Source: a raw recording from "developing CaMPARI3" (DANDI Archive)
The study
CaMPARI is a fluorescent calcium sensor that violet light converts permanently from green to red while calcium is high. Its fluorescence also dims reversibly on binding calcium, the opposite sign to GCaMP. The authors compared CaMPARI1 and candidate variants in living mouse visual cortex.

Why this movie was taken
It is one of many recordings made to compare variants. Variant 16 was delivered by retro-orbital injection of a PHP.N-capsid virus. Two-photon imaging, 950 nm, 110 µm deep by the recording's name, during visual stimulation (type and timing not stored). The metadata also mentions photoconversion; no violet light is stated for this clip. Left: fluorescence, fixed contrast; active neurons should darken. Right: same area, fall below each pixel's 85th percentile in this clip, in noise units (1 black, 10 white), so a calcium rise would light up. The clip is 59.6 s, 150 frames about 0.4 s apart, each averaging 12 raw frames, with smoothing in time and space. It is a crop (172 of 512 px, enlarged 2-fold) from late in the recording; crop and excerpt were chosen using the authors' traces, so not a random sample. Flickering mottle is noise; movement, bleaching, stray light or vessel shadows can also show, and none was corrected. Scale unknown; no structures labelled.

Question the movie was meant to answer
Does this variant's fluorescence change in the living cortex during visual stimulation, and if so where, when and for how long?

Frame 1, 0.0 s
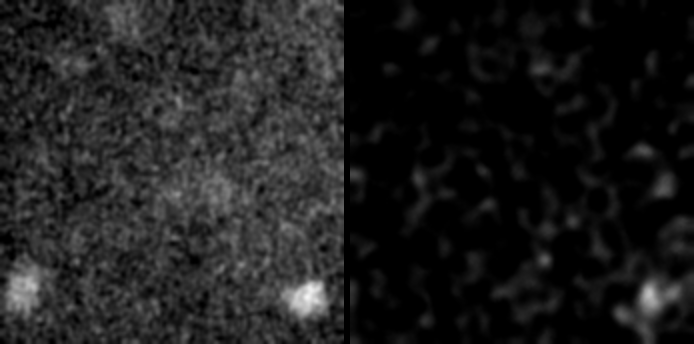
These are probably neurons near the top of layer 2/3 in a living mouse's visual cortex. The PHP.N capsid crosses from blood into brain and favours neurons, so scattered cells make the sensor. When a neuron fires, voltage-gated channels admit calcium, which is then pumped out or buffered over a second or so. In CaMPARI, calcium-loaded calmodulin grips its partner peptide and disturbs the chromophore of the attached Eos-derived protein: green emission falls, then recovers as calcium leaves. With no violet light stated, this reversible dimming is the readout here, and the experiment asks whether visual drive produces it in variant 16.

Two compact bright bodies, probably somata with strong expression, stand out from a faint haze that likely combines neuropil, out-of-focus cells and weakly expressing cells. The brighter soma already sits clearly below its own upper fluorescence level, with the strongest signal on the dip map over its body and patches beside it, whereas the other bright soma shows almost none. The brighter cell may therefore hold raised calcium as the clip opens, but a slight shift of the tissue could also darken it, particularly along its edges. Recovery in place, with the neighbour unchanged, would favour calcium.

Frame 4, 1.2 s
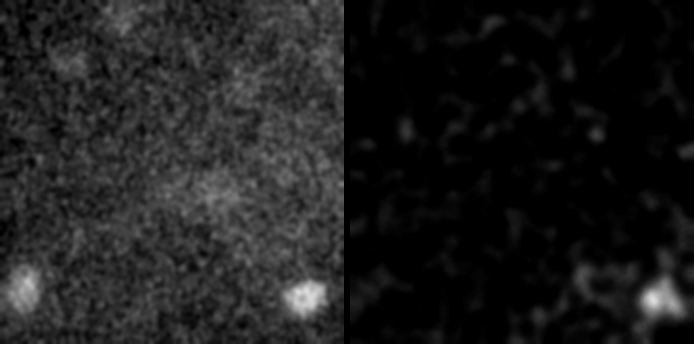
The brighter soma stays dim, so if this is calcium, the cell is holding its load or the sensor has not yet let go of it. On the dip map, its separate patches merge by 0.4 s into one domain covering most of the cell body, which persists through 1.2 s; the slight further fading of the cell is within noise. A hold this long need not mean repeated firing: purified CaMPARI1 releases calcium at only about 0.29 per second, a time constant near 3.4 s (PMC6202339), so a brief burst before the clip could still be visible. Variant 16's own rate is not given here.

The other bright soma shows only a faint dip and the rest of the field keeps its brightness, which argues against a field-wide loss of light. The dip is strong in the middle of the cell, as a calcium rise throughout the cytoplasm would predict, but its lobe along one flank could still come from noise or a small local shift. No recovery is visible yet, so calcium is a plausible reading rather than an established one.

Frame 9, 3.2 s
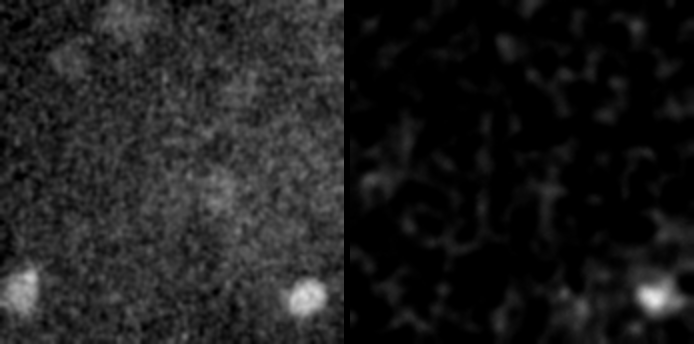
The brighter soma still shows no recovery, so if calcium is responsible, its load has now lasted more than three seconds. That would require continued spiking, with calcium entry through voltage-gated channels keeping pace with pumps and buffers, or a sensor that lets calcium go slowly. The dip over the cell's middle persists throughout and is slightly stronger from about 2.4 s, while the other bright soma stays nearly free of dip.

The flank lobe is less secure as a calcium signal: it fades by about 2.0 s as the soma's outline becomes rounder and shifts slightly toward that flank, and the remaining dip now leans to the opposite side. The other soma's outline changes a little too, so small tissue movement probably shapes these edges. Movement explains the persistent centre less easily, but a slow focus shift could still dim it. The faint dip patches around the cell keep changing and do not establish dendritic or neuropil activity.

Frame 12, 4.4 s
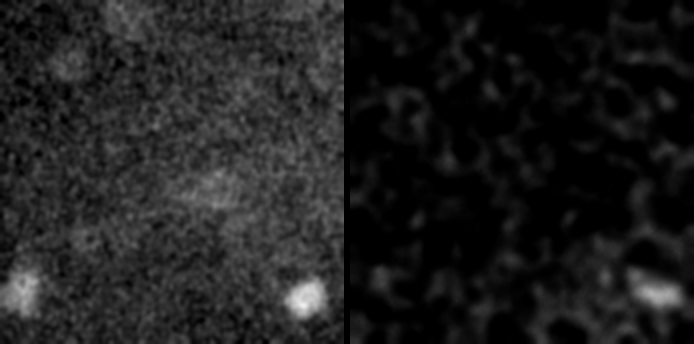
The brighter soma remains dim, so any raised calcium is still largely in place. The dip over its middle holds through 3.6 s, then eases by about a fifth by 4.4 s as the cell brightens slightly. Slackening firing with pumps and buffers gaining on entry could do this, but the change is no larger than the noise expected for a body this bright, so it does not establish a recovery.

The dip also flattens into a lopsided band. Calcium should equilibrate across a small soma well within a frame, so the changing shape says little about calcium and more about noise and slight tissue jitter; the cell's position shifts by less than a pixel. The faint, probably out-of-focus body in mid-field keeps its brightness, giving no sign of a general focus change. The other bright soma shows only a weak dip, and the faint patches near the brighter cell are individually unconvincing as neuropil activity.

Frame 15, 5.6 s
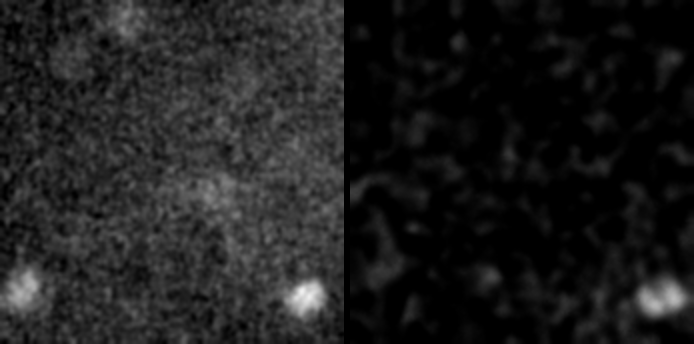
The brighter soma holds its dimming almost unchanged for another 1.2 s, so if calcium is responsible, entry and removal are close to balanced or the sensor is slow to release it. Its mean brightness barely moves, while the dip's shape passes from a lopsided band to a rounder, two-lobed domain that fits the cell body by 5.6 s. Nothing here requires a new bout of firing.

A dip filling the soma's outline favours a cell-wide cause, either calcium or a change in the light reaching the cell. The weaker notch between the lobes could reflect a nucleus with less sensor, but noise or a small shift could also produce it. The other bright soma still shows only a weak dip. With the dimming now lasting over five seconds and no full return, a calcium transient is still unproven.

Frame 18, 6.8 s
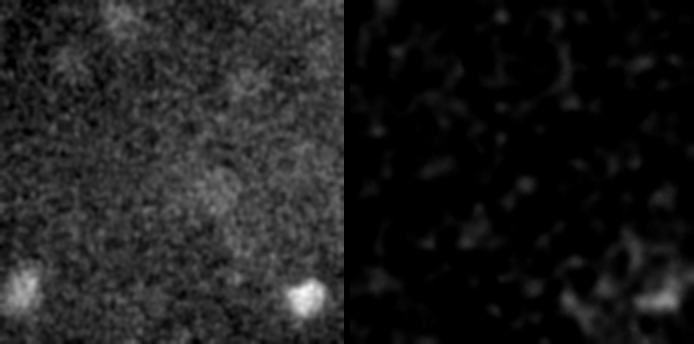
The brighter soma brightens slightly but stays well below its own upper level, so any calcium still has not cleared. The dip holds over the whole cell body through 6.0 s, then weakens over the next two frames to a band across the soma at 6.8 s. Easing firing with pumps and buffers removing calcium could begin this way, but the change is only about twice the cell's noise level and leaves most of the dip in place, so it may be a fluctuation.

The band's uneven shape is not informative about calcium, which would spread evenly through so small a cell; noise and slight jitter explain it better. A faint body in the upper field becomes more distinct from 6.4 s, but the one in mid-field does not brighten with it, so the frames do not show a common change of focus. The faint loops of dip beside the soma persist for a few frames and could be active neuropil or noise. The other bright soma still shows only a weak dip.

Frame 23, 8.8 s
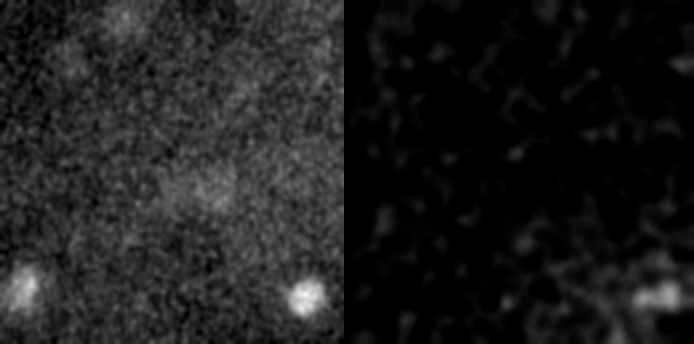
The brighter soma does not clear its dip, so any calcium in it is either still being replaced or is slow to leave the sensor. From 7.2 to 8.0 s the dip holds as a slanted band, slightly stronger than at 6.8 s, and by 8.8 s it is a two-lobed domain over the cell body. The cell's brightness varies by only a few percent of its own light meanwhile, which noise alone can produce, so the dimming is best read as one continuing state.

The persistent centre suits raised calcium. The slanted band runs slightly past the cell margin, where noise, a small shift or dimming of nearby neuropil could each contribute. The faint upper body that had sharpened fades again by 8.8 s, while the mid-field one persists, so the faint bodies do not move together. The other bright soma shows only weak, changing patches. Nearly nine seconds of dimming fits a slow drift at least as well as a discrete visual response.

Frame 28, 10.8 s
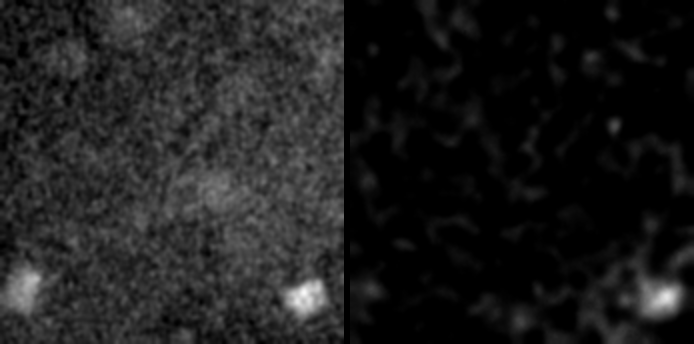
The brighter soma stays dim, with no step that would mark a new bout of firing. Its dip is a band across the cell through 9.6 s, blurs at 10.0 s and is compact over the soma by 10.8 s. It looks stronger then, but the cell's overall brightness has fallen by no more than its noise allows, and it was as dim at the start of the clip.

The clearer change is in the other bright soma, which loses light from about 9.6 s while a weak dip develops over and beside it and it becomes more elongated. A small calcium rise there could do this, but so could slight jitter, and the cell lies close to the edge of the view. It can no longer serve as a strictly unchanged neighbour. Some of the brighter soma's dimming could therefore come from a cause shared by both cells, although its own dip remains much stronger and the rest of the field stays steady.

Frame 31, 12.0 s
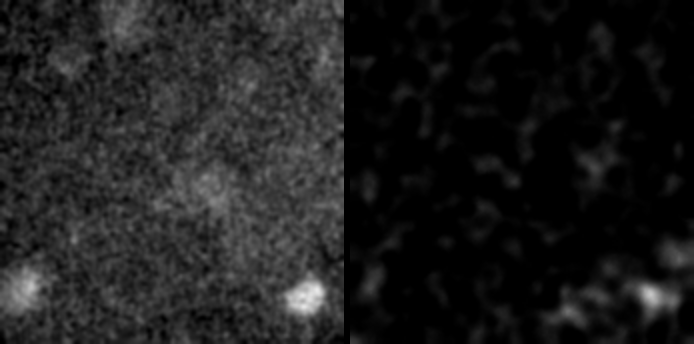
The brighter soma remains dim, and its calcium, if that is the cause, has not measurably changed. The dip is strong at 11.2 s and slightly smaller and weaker by 12.0 s, a difference within noise, while the deepest dimming moves across the cell to the opposite flank. Calcium should equilibrate across a small soma well within one frame, so this slide reflects noise or slight tissue jitter rather than calcium moving through the cell.

The other bright soma reaches its lowest brightness so far and carries a weak dip of its own, less than half as strong as the brighter cell's. Either a small calcium rise or a disturbance common to both cells could explain it.

A separate patch just beyond the brighter soma strengthens by 11.2 s, then broadens. It outlasts ordinary flicker, so it could be active neuropil or a weakly expressing neighbour, but noise carried over by the smoothing fits as well.

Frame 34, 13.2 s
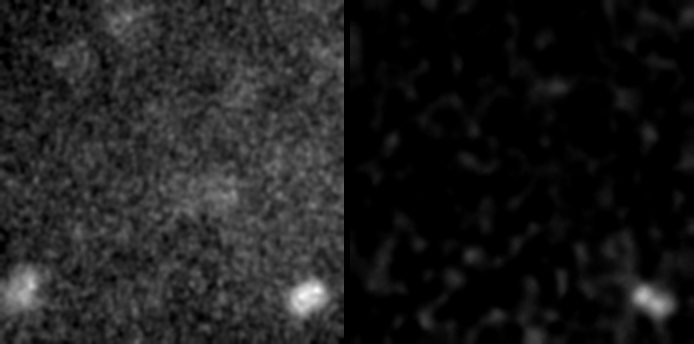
The brighter soma is still dim at 13.2 s, with little change in its overall brightness, so calcium entry and removal remain close to balance if calcium is the cause. The dip's weaker lobe fills in to leave two nearly equal lobes across the cell body. A more even dip suits a load shared through the cytoplasm, but its shape has varied throughout and is within reach of noise.

The other bright soma regains part of the light it had lost by 12.0 s, and its weak dip eases. The two cells therefore do not follow each other closely from second to second, which weakens a purely shared cause such as a loss of light.

The patches around the brighter soma largely fade between 12.4 and 13.2 s, including the one suspected of being active neuropil or a weakly expressing neighbour. Calcium clearing from fine processes could be this quick, but so could noise. No visual response can be timed here.

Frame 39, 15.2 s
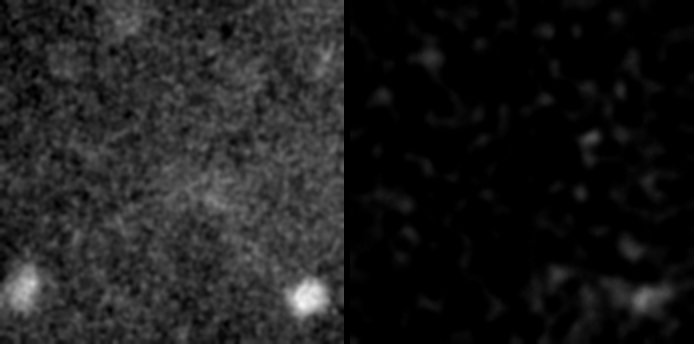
The brighter soma now starts a recovery that goes beyond its earlier fluctuations, as expected if its firing eases and pumps and buffers pull calcium below the level held for the past thirteen seconds. Its two dip lobes merge by 13.6 s, then weaken to a ragged patch by 14.8 s as the cell body brightens and fills out. By 15.2 s only about 40% of the dip has been regained, so most of the presumed calcium load, or of the sensor that bound it, is still there. The return so far is gradual.

A broad, faint dip remains visible beside the soma. It is not new: the tissue around the cell has been slightly dim throughout, and stands out more as the soma's own dip shrinks. Active dendrites or neuropil could do this, as could a local loss of light affecting cell and surroundings together. The other bright soma also brightens, by roughly a tenth of its light above background, and loses its weak dip, which again allows a small shared contribution.

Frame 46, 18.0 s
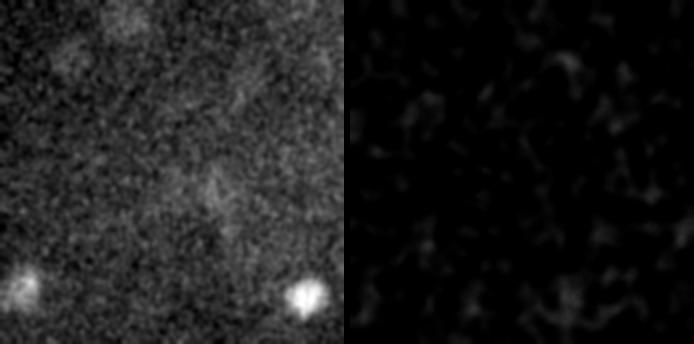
The brighter soma completes its recovery, as expected if firing has eased enough for pumps and buffers to clear the calcium and for the sensor to release it. The return accelerates: about 60% of the lost light comes back between 15.2 and 16.8 s, and the dip is nearly gone by 17.2 s, its residue having contracted to a spot on the way. With the slow start from 13.6 s, the whole return takes about 3.5 s. The final step is faster than a simple decay at purified CaMPARI1's release rate, about 0.29 per second (PMC6202339), so a calcium reading needs faster release by variant 16 in the cell.

The whole body brightens by the same proportion from centre to margin, without a measurable sideways shift. That suits calcium throughout the cytoplasm and argues against simple blurring, while the reversal rules out bleaching alone. However, the tissue just around the soma brightens over the same seconds and the rest of the field does not. Dendrites and neuropil sharing the activity could explain this, but so could a local focus change or a passing shadow. The other bright soma stays near its recovered level, varying within noise.

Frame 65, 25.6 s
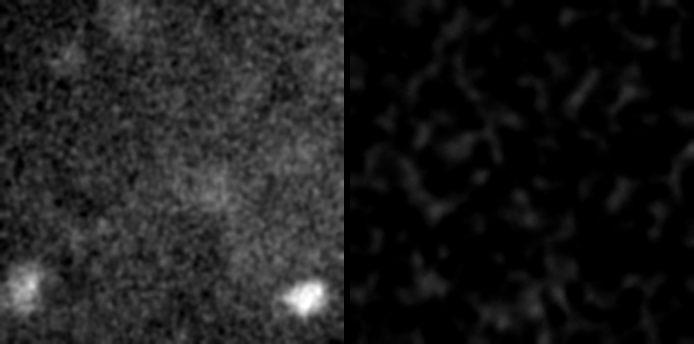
The brighter soma stays near its upper fluorescence level for the next eight seconds, as expected of a neuron at rest: channels admit little calcium, pumps hold it low, and the sensor stays in its calcium-free, bright state. No dip lasts over the cell body from 18.0 to 25.6 s, so recovery has reached a plateau rather than another brief fluctuation. Some of its brightest points now reach the display's ceiling, so a slight dip at its centre could be hidden. Any visually driven spiking here is absent or too weak to exceed the noise. Layer 2/3 neurons often fire sparsely, but a tissue or light change that has settled would look the same.

The soma still changes outline, becoming slanted and narrower by 25.6 s with almost no dip, so such changes come with noise and do not by themselves dim the cell. The patch beside the soma strengthens at 19.2 s and the tissue around the cell dips weakly again until about 21 s while the soma stays bright, so soma and surroundings are not tied together throughout. The other bright soma shows no sustained dip.

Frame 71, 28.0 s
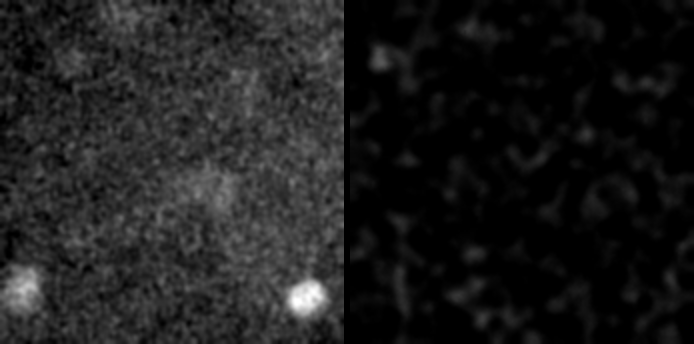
The brighter soma remains near rest by this readout, with calcium probably low and most sensor in its bright, calcium-free state. A very weak dip comes over about a third of its body near 26.4 to 26.8 s and fades as the cell rounds up by 28.0 s. The other bright soma dims slightly at the same time, and the whole field loses a trace of light, so a shared cause or noise is likelier than firing in both cells. If stimuli were shown here, they caused no clear response.

Beside the other bright soma, a weak dip appears along its inner flank at 27.2 s, narrows toward the cell edge at 27.6 s and is a faint strip by 28.0 s. About a second would suit calcium rising and clearing in a neighbouring process. However, that soma's body dims and then recovers over the same second and shifts slightly away from this flank, so edge displacement or noise remains likelier than local firing.

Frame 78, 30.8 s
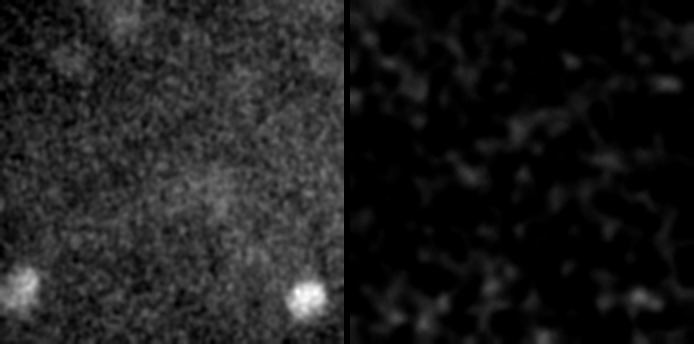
The brighter soma ends about twelve seconds of apparent rest with a weak dimming, as a little calcium entry from one or a few spikes might produce. It starts at 29.6 s, covers about three-quarters of the cell body by 30.0 s and continues through 30.8 s, when it is deepest over part of the cell. At most the cell loses about 40% of what it lost in the early dip. Its breadth over the soma suits calcium better than an edge shift would, but its mean strength only matches the strongest patches elsewhere in the field, and a bright soma in another recording from this mouse wavers as much. Because the data are smoothed in time, successive frames are not independent support.

The field as a whole loses a trace of light over the same interval, which may add a little. The strip beside the other bright soma fades by 29.6 s and that soma shows no sustained dip, so neither gives evidence of firing.

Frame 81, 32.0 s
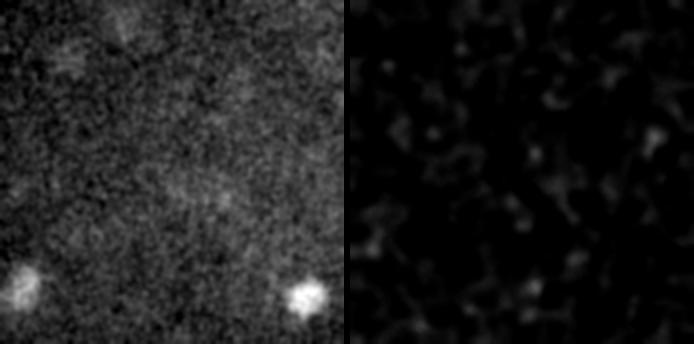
The brighter soma does not sustain its weak dimming: the dip eases from 31.2 s, has mostly gone by 31.6 s, and by 32.0 s the cell body is rounder and back near its plateau. In all it lasted about two seconds. One or a few spikes could leave such a trace, with pumps clearing the calcium and the sensor releasing it, but a dip this weak is also within reach of noise carried across frames by the smoothing. The cell therefore returns to apparent rest, with low calcium and most of its sensor in the bright state, and the brief episode stays a candidate only.

The other bright soma shows no dip over its body for most of this second. Small patches elsewhere, including a curved one near the faint mid-field body, are no stronger than the surrounding mottle and match no cell outline, so they give no evidence of neuropil activity or a visual response.

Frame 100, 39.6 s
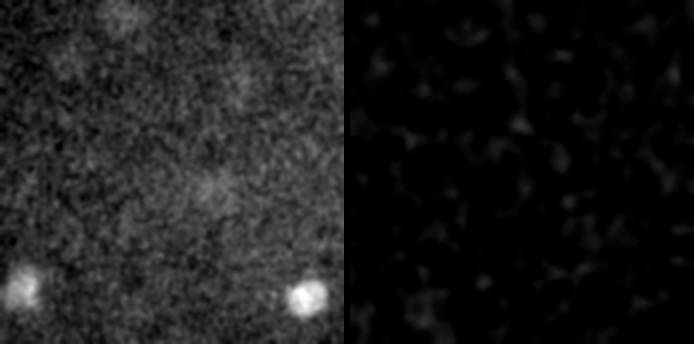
The brighter soma stays near rest by this readout for another 7.6 s, probably with low calcium and most of its sensor in the bright, calcium-free state. It is slightly dimmer between about 33 and 36 s, by roughly a quarter of its early loss, then returns to its plateau by 37.2 s. A little calcium could do this, but so small a change is within noise. The other bright soma also dims for less than a second near 32.4 s and recovers. The faint upper and mid-field bodies only vary with the noise, so there is no clear sign of neuropil activity or a shared response.

No strong dip has come for more than twenty seconds. If visual stimuli repeated within it, this cell either did not prefer them or fired too few spikes for variant 16 to show clearly. Both somata hold their average brightness, so bleaching is slight over this time. The early dimming remains the one substantial change, and without a second strong episode, calcium and a slow focus or light change that later settled cannot be separated.

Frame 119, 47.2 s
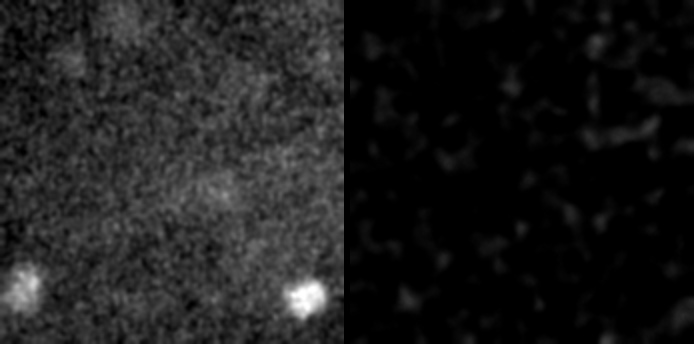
The brighter soma dims weakly once more, as a small calcium entry from a few spikes might produce. The dip builds from 40.8 s, covers most of the cell body at 41.2 to 41.6 s and is gone by 42.8 s. It reaches just under half of the early loss and resembles the brief dip near 30 s. Two such dips over the same soma are suggestive, but each is within reach of noise. The cell then stays at its plateau through 47.2 s, with calcium probably low.

The other bright soma looks patchier and fainter at 46.0 s, with a small dip concentrated at one part of its body that stands out from the nearby mottle and has gone by 47.2 s. A spike or two could do this, but calcium should involve the whole soma, so noise or a small shift is likelier.

An elongated dip appears beyond the brighter soma at 47.2 s, slightly firmer than the mottle. A stretch of active dendrite or neuropil could look like this, but no process is visible there. It would need to persist or recur in place to count as calcium.

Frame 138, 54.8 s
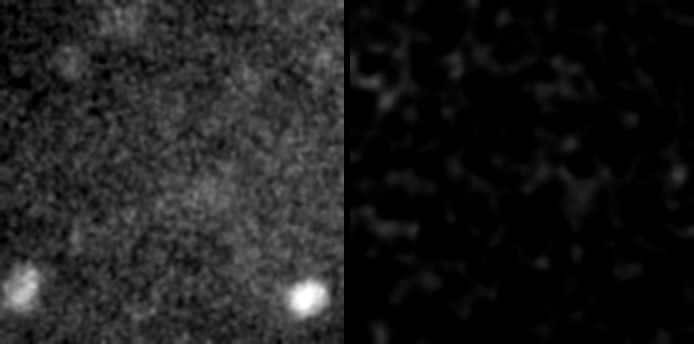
The brighter soma stays at rest by this readout, extending the quiet since its weak dip near 41 s to about twelve seconds, probably with little calcium entering and most of its sensor in the bright state. Its body shows no clear dip through 54.8 s, and small patches that appear beside it do not last. The other bright soma is also steady, which supports reading its patchiness at 46.0 s as noise.

The elongated dip beyond the brighter soma is gone by 48.4 s and does not recur, so it gives no convincing evidence of dendritic or neuropil activity. The faint mid-field body looks more diffuse at 54.8 s, with a weak dip around it. A little calcium entry could do this, but the dip is no stronger than the mottle elsewhere. If stimuli continued here, variant 16 reported no clear response, and the early dimming remains the only strong episode, of uncertain cause.

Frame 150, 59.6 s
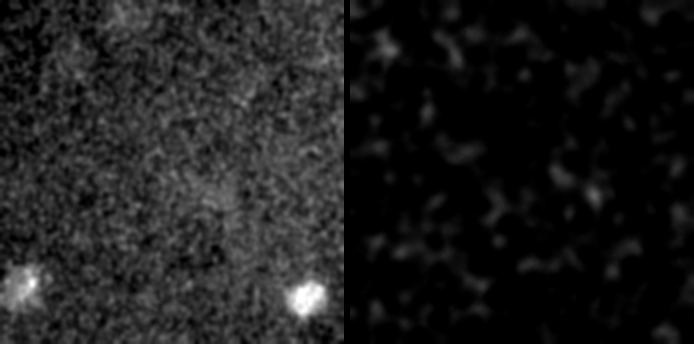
The brighter soma ends the clip at rest by this readout, nearly 42 seconds after its recovery with no lasting dip, as expected if little calcium enters and most of its sensor stays calcium-free. Only weak, brief dips near 30 and 41 s interrupted that rest. The other bright soma looks patchier at 59.6 s but has no matching dip over its body. The whole field is grainier then, probably because smoothing has fewer frames to draw on at the clip's end.

A loose mesh of weak dip between the faint upper and mid-field bodies spans 57.2 to 58.0 s, changes shape and is gone by 58.8 s. Brief neuropil activity could do this, but noise is likelier.

Variant 16 thus shows one substantial, reversible dimming, already under way at the start and over by about 17 s. It is strongest in one soma, about 17% of its light above local background, weaker in the tissue around it, and smallest in the other bright soma. Sustained firing or a local change of focus or light could explain it. Without its onset, a strong repeat or stimulus times, it cannot be called a visual response.

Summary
Scattered neurons in mouse visual cortex carry CaMPARI variant 16. Spikes open voltage-gated channels; calcium-loaded calmodulin then disturbs the chromophore and the sensor dims, recovering as calcium is pumped out or buffered and leaves the sensor.

Of the two bright bodies, probably somata, the brighter one changes most. It is already dim at 0.0 s and stays so through about 13 s, by roughly 17% of its light above local background and in the same proportion from centre to margin. Its ups and downs in that time are within noise, so separate bouts of firing cannot be read from them. It recovers slowly from 13.6 s, then quickly: half by about 16 s and nearly all by 17.2 s. It then stays near its upper level to 59.6 s, apart from weak, brief dips near 30 and 41 s that noise could produce. The tissue around it is slightly dim and recovers alongside it, and the other bright soma is dimmer by about a tenth, most clearly near 12 s, returning by about 15 s. The rest of the field hardly changes. Sustained firing could hold calcium high and then ease, but a local change of focus or light could do the same. The reversal excludes bleaching alone.

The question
Partly. Fluorescence does change: one soma is dimmed from 0.0 s or earlier and returns to its upper level by 17.2–18.0 s. The frames at 0.0, 6.8 and 15.2 s show the dip, and those from 18.0 s onward show the recovered state. "Where" and "when it ended" are answered, but the onset and full duration are not, because the clip opens with the cell already dim. Whether calcium caused it is unproven. Sideways movement was less than a pixel and cannot explain it, but focus and local light were not controlled. Whether vision caused it cannot be judged: stimulus times are missing and nothing strong repeats. The later quiet could mean few spikes, no preferred stimulus or low sensitivity. A chosen crop cannot rank the variant.

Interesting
1. The dip lasts at least 17 s and ends with a rise of about two seconds from 10 to 90%. Purified CaMPARI1 releases calcium at about 0.29 per second (PMC6202339), which could prolong a dip but would make its end slower than this, unless variant 16 is faster. Confidence in the dip is high, in calcium moderate to low. Co-expressing a calcium-insensitive red protein would expose focus or light changes; cell-attached recording would give the spikes.

2. The brighter soma dims strongly; the other, only a little over half as bright above background, dims slightly. Sparse or stimulus-selective firing could explain this, as could different positions relative to the focal plane or to a local shadow. Confidence is high in the difference, low in selectivity. Repeated, timed stimuli with registered image stacks would test it.

3. The tissue around the brighter soma, out to about four times its radius, is also dim early and brightens within the same few seconds. This could be active dendrites and neuropil, or a local loss of light covering cell and surroundings. Confidence in the surrounding dip is high, in its cause low. Dips that follow traced processes in unsmoothed data would favour neurons; a smooth patch that also dims a calcium-insensitive marker would favour light or focus.

